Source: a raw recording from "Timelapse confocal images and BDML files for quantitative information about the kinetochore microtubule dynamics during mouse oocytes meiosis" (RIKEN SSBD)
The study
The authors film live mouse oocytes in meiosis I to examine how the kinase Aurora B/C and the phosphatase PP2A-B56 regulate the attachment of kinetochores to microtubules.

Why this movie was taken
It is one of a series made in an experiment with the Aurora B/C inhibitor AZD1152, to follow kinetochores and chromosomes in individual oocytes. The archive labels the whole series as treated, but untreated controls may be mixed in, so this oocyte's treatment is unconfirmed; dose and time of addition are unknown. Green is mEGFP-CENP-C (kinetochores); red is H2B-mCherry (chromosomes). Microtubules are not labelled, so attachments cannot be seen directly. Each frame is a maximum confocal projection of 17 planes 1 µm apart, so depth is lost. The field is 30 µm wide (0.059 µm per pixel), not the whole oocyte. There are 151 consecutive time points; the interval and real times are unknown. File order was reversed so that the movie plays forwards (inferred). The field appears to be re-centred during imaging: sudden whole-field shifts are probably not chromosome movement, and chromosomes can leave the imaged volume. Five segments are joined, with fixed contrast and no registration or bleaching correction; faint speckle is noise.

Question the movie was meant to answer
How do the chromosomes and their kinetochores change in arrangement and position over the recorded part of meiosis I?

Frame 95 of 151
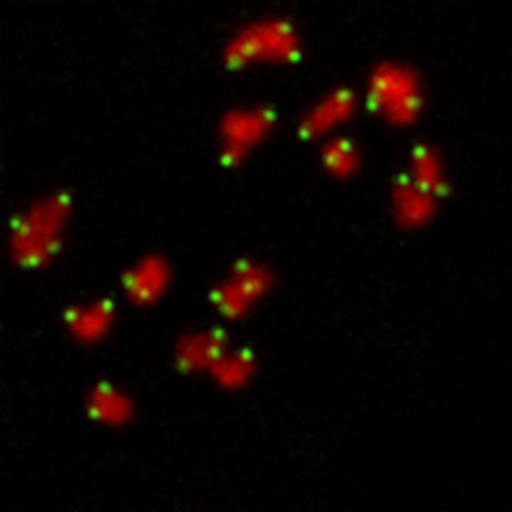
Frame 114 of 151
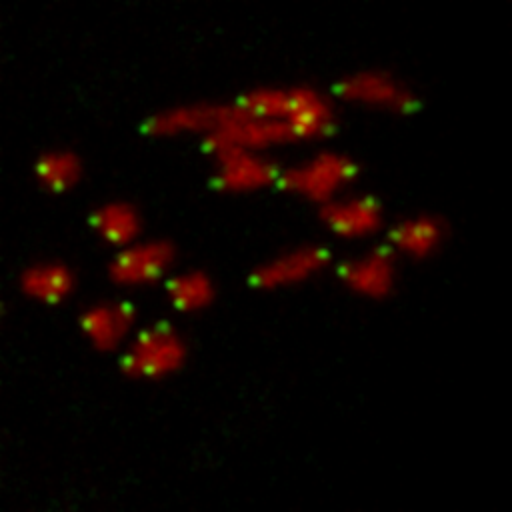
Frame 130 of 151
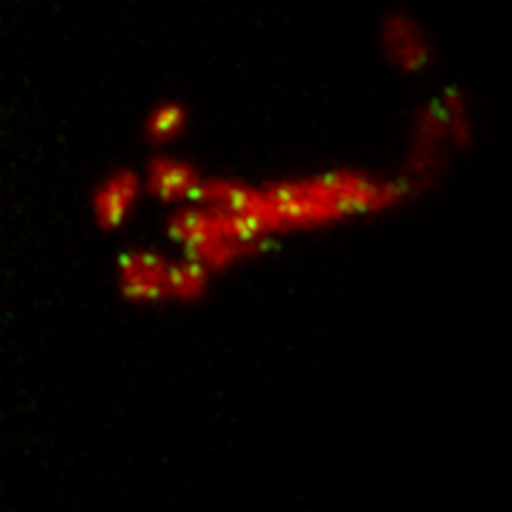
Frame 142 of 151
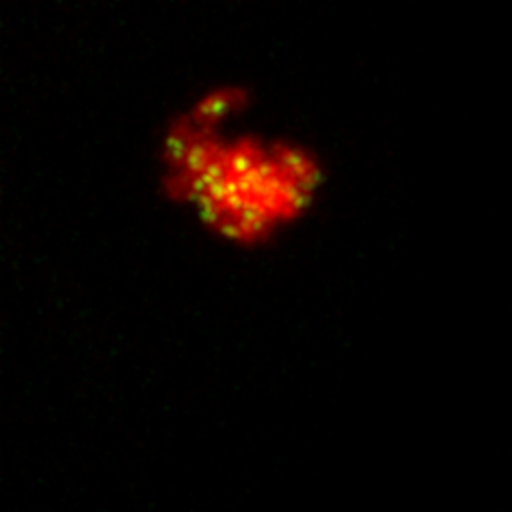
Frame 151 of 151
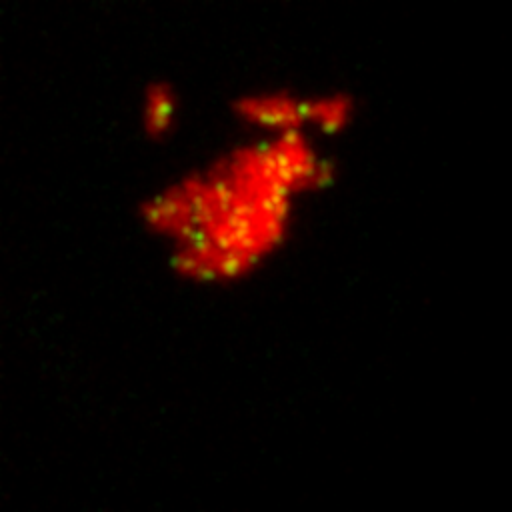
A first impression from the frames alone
Close CENP-C doublets appear late and resolvable foci exceed 40. Seen: foci that had been single round spots increasingly appear as tight doublets or elongated spots from frame 127, and about 46–49 are resolvable by frames 150–151, although crowding should lower the count. Established: 20 bivalents give 40 foci while each sister pair acts as one unit in meiosis I. Inference: some sister kinetochores may be coming apart before any visible homologue separation, which would uncouple sister-kinetochore separation from bivalent resolution. Accidental neighbours in a crowded projection and noise peaks are strong alternatives.

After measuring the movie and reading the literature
Kinetochore dots split during an apparently failed division
Late in this one movie many kinetochore dots of a mouse egg cell become close pairs, as they also do in the three other cells opened at the moment those divide, but here the chromosomes stretch out and fall back into one mass, so the pairs probably mark a division that began and failed.

The tests that would settle this come first, because they could not be run: a 3D count, and spreads stained for Rec8 and shugoshin. The data are maximum projections of one oocyte, which can place unrelated kinetochores side by side. The drug status of the oocyte is unknown.

In meiosis I each sister-kinetochore pair acts as one unit, so 20 bivalents should give 40 CENP-C dots. The first reader saw dots turn into doublets late in the movie. In this oocyte that is real. In 21 frames before (101-121) on average 7% of isolated dots are elongated; in all 25 frames from 127 to 151 the fraction is 24-64%, with no overlap. It survives a stricter isolation rule (7% to 34%). The short axis does not widen and directions are mixed, so defocus and motion do not explain it. Random placement of 40 spaced single dots gives 13-25% and reaches the real value in none of 16 runs at seven of eight late frames tested, once at the eighth.

Several measurements cut the other way. Counts above 40 are clear only at frames 150-151 and vanish at a strict threshold; at 128, 134 and 142 the count is at or below the single-dot expectation. Another oocyte exceeds 40 before anaphase. Late round dots are brighter than one kinetochore should be, so some are merged. The spacing of about 0.5 um is close to the 0.42 um that the same fit returns for early dots. The bright peripheral doublet has ambiguous identity. Crowding therefore supplies part of the effect.

The other oocytes suggest the meaning. All three show a similar increase at visible anaphase I, one of them only with a brightness cut chosen for its noise. Sister-kinetochore individualisation in anaphase I is known and needs separase, although it is described in late anaphase, later than the onset seen here. In the main oocyte the change coincides with the chromatin stretching to 18-26 um and then collapsing to about 10 um, partly because bodies merge. That resembles the polar-body extrusion and retraction reported when Aurora B/C is disrupted, but membrane, spindle and separase were not imaged, so this cause is inferred.

My reading is a failed anaphase with roughly normal sister-kinetochore individualisation. The first reader's stronger claim, splitting uncoupled from bivalent resolution, is not shown: homologues may have been released yet stayed together. The nearest opened paper is PMC12436617; what is left as new is one oocyte with doublets and no visible segregation. The source paper was not found.

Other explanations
1. Crowding or accidental neighbours. Contributes roughly a quarter to a half of elongated late foci (null 0.13-0.25 against real 0.27-0.64), and some late blobs are too bright to be one kinetochore. Against it as full cause: 0 of 16 spaced-single runs reach the real value at seven of eight late frames. The null places foci at random in the projected chromatin; real kinetochores may cluster more, so it is not excluded in the mass. About 15% as the full explanation.

2. Sister splitting before homologues are released (the first reader's reading). Compatible with the pixels. Against: coincides with the chromatin stretch, and matches the anaphase change in 3 of 3 other oocytes. Untestable in a projection. About 10%.

3. Stretching of a single sister-pair focus by microtubule pull (for example merotely) without true separation. Separation is near the resolution limit. Against: elongation persists after recoil (0.25-0.58 in frames 139-146), although pull could persist. About 7%.

4. Defocus, motion between planes, noise, bleaching or a splice: minor width constant, orientations mixed, no duplicate frame and no jump in frame difference at 127. About 3%.

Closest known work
PMC12436617 (opened in part), nearest: sister-kinetochore individualisation in mouse oocytes depends on separase and takes place in anaphase I, stated as late anaphase I, citing Gryaznova 2021 and Ogushi 2021. Same event. Differs: homologues segregate. Left as new: one oocyte in which the doublets appear without visible segregation.

PMC3937256 (opened in part): disrupted Aurora B/C gives univalents, failed cytokinesis and polar-body retraction, likened to AZD1152 and ZM447439. Same probable fate. Differs: no sister-kinetochore doublets in the passages read.

PMC8629431 (opened in part): Ogushi 2021, live eGFP-CENPC; centromeric REC8 cleavage splits sister kinetochores, placed in late telophase I. Same marker. Differs: later timing, no Aurora inhibition.

PMC3898714 (opened in part): kinetochore-targeted TEV cleavage of REC8 splits sister kinetochores of univalents by >1 um without loss of arm cohesion. It also reports that univalents can segregate without congression when the checkpoint is overridden. Differs: engineered.

PMC4755749 (listing only): separated sister kinetochores in human oocytes in meiosis I. Differs: human, age-related.

PMC8013787 (opened in part): deprotection at meiosis II; background only.

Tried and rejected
Peak count above 40 as proof: rejected; it depends on threshold, holds clearly only at 150-151, and other3 also exceeds 40 before anaphase.
Member intensity as a clean half test: rejected; late round foci carry 1.3-2.8 shares.
Two-spot separation alone: early foci already fit at 0.42 um.
Green autocorrelation width: mixes crowding with splitting.
Upper-left doublet as a sister pair: ambiguous, green above but red below a bivalent's share; automatic tracking was lost before 127, apart from one hit at 125.
other2 with the original cut: unscorable from noise.
Aligning movies by breakdown time: not reliable from intensity.
Duplicate frames or splice jump in 112-151: none found.

